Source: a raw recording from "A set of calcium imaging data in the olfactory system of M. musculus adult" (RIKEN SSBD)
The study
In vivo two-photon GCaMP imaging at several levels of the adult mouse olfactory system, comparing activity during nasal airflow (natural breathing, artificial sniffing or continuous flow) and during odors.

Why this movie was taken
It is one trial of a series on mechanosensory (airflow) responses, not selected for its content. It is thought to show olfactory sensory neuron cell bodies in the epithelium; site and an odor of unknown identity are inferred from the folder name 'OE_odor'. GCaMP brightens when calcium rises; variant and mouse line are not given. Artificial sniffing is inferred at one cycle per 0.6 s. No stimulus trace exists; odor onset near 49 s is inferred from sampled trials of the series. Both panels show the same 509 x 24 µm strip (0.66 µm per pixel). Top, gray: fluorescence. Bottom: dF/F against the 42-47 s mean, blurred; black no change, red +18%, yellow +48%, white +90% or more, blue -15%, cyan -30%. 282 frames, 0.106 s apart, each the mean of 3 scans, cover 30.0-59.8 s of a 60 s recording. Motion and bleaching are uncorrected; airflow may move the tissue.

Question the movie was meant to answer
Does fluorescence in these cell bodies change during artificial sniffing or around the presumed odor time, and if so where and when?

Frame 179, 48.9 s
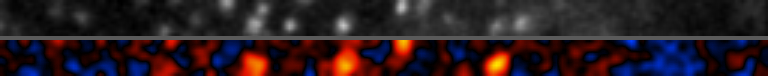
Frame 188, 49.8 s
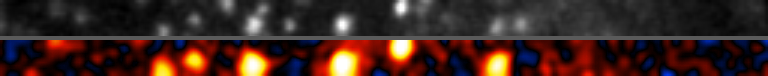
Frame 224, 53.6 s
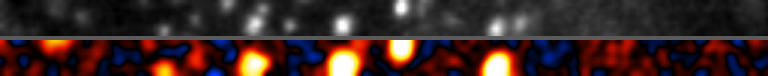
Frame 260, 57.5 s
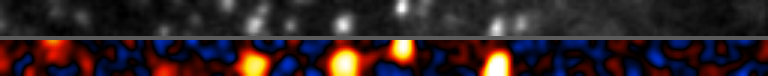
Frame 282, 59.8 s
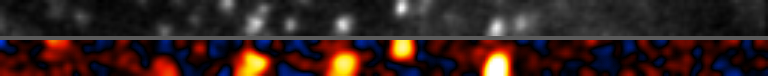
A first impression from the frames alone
Possible odor-linked suppression in cells that do not respond. Seen: after the response begins, the soma between the responders looks dimmer than at 42.7-45.6 s and is clearly below baseline at 55.5 and 58.0 s. The bright soma beside the haze also looks weaker, with below-baseline patches next to it at 49.8-50.4 s. Earlier focal shifts moved these two cells in opposite senses, so a joint fall would be harder to blame on one depth shift. Established: odors can inhibit some sensory neurons. Inference: inverse agonism or loss of spontaneous activity is possible. The notes read both as near baseline between dips, so the effect may be small and some of it (55.5, 58.0 s) coincides with focal lows.

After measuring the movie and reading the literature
No repeatable joint odor-linked dimming in two cells
Two smell-sensing cells that seemed to dim when an odor probably arrived do not dim together in any of four trials of the same field; one stays level or brightens, and the other is slightly lower in three trials and higher in one, which is too uncertain to call inhibition.

Three tests that odor suppression needs could not be run: there are no blank trials, no odor trace, and no z-stack or breathing trace. What could be tested, in four trials of the same field and the same two cells, does not support a joint fall.

Odors can silence sensory neurons, so two resting cells that dim as neighbors light up deserve a check. The joint fall occurs in 0 of 4 movies. Soma B, beside the haze, is not lower after onset in any of 4: +0.3 to +8.8%. Its short low at 49.5-50.8 s here is -5.9% background-subtracted but -1.5% raw, and is absent from the other three. B was about 15% dimmer around 32-33 s and rose near 42.5 s, so the display's 42-47 s reference is a high point for it.

Soma A is less clear. It is lower in 3 of 4 movies (-4.4, -0.9, -2.1%) and higher in one (+2.2%), with a mean of -1.3 +/- 1.4%. Its dips near 55.5 and 58.0 s are real and occur with dips in three other unresponsive cells, but are deeper: -9.1 and -14.8% against -6.0 and -11.1%. Several results go against my reading: relative to those cells A is lower in 3 of 4 movies, its deepest lows are deeper after onset in 3 of 4, and it was rising before onset in 4 of 4. Regression steps are below zero in 2 of 4 and above zero in 1. An average loss of up to about 6% in A is therefore not excluded.

The measurement works: six responders rise at least 85% in 4 of 4 movies, and an injected 10% loss is recovered in both cells. The result does not depend on registration, and neither cell clips.

Processing could have helped create the impression. The dF/F panel divides by one short reference window and blurs beside very bright responders; the excerpt omits the first 30 s; and one thin optical section lets depth motion alter brightness. There is no projection, and averaging three scans cannot by itself make a fall lasting seconds. Depth motion is inferred from A and B moving oppositely with the strip; it was not measured.

This covers two cells in one field, presumably one animal. The nearest paper opened, PMC7335155, images such somata and notes that inhibitory responses are easier to detect in glomeruli; a 2020 Cell Reports paper on inhibition in these neurons could not be opened. The likely source paper was not readable. Nothing is left here as new.

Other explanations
1. Weak odor inhibition of A alone. For: negative in 3 of 4 movies, against a rising pre-onset trend in 4 of 4. Against: +2.2% in movie 66; mean -1.3 +/- 1.4%, t = -0.95; no blanks. About 12%.
2. Odor inhibition of B. Against: not lower in any of 4 movies, including a right-half ROI (+1.5 to +6.8%). Light bleeding from the adjacent responder could hide a loss; its size was not measured. About 3%.
3. Bleaching as sole cause. Against: A rose before onset in 4 of 4. Unlikely.
4. Background subtraction. Contributes: B's 49.5-50.8 s low is -5.9% subtracted, -1.5% raw; soma x450 is -2.2 to -8.1% subtracted but -0.6 to +1.8% raw. It does not explain A in this movie, which is also lower raw.
5. Clipping, duplicate frames, lateral motion. No pixel in A or B reaches 255 (maximum 185), registration choice does not change the result, no duplicate frames. Rejected.

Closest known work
PMC7335155 (opened): nearest paper opened. Same: two-photon calcium imaging of mouse OSN somata in vivo, by a method adapted from Iwata. Different: motion-corrected and demixed; its subject is antagonism in odor mixtures, with a remark that inhibitory responses were more easily detected in glomeruli than in somata. Nothing is left as new here.
PMC9354957 (opened): OSN soma imaging method with motion compensation; no result on this field.
Inagaki et al. 2020, Cell Reports, 'Widespread inhibition, antagonism, and synergy in mouse olfactory sensory neurons in vivo' (no PMC id found; not opened; title): by title the closest form of the proposed effect.
PMC7443284 and PMC8260259: tried, not open. PMC5676773 (not opened; abstract): odor-evoked inhibition in Drosophila OSNs.

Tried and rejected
First proxy included soma x450, whose background-subtracted signal falls while raw does not; that biased A's ratio toward zero (-1.2%). Redone without it: -1.7% subtracted, -3.2% raw. First registration used A and B in its template; redone without them, same result. Sliding pre-onset null: overlapping windows, not used as a test. Soma x56, first listed as a non-responder, rises slowly (+27 to +34%) and was left out. Blue-pixel fraction of the dF/F panel: A 0.48 to 0.62 in this movie, 0.50 to 0.37, 0.54 to 0.50, 0.48 to 0.56 in 66-68; B falls in 4 of 4. The 5% injection starts from A's existing -1.3%, so its t of -4.8 overstates sensitivity; the interval is used instead. Black level is unknown, so percentages are approximate.

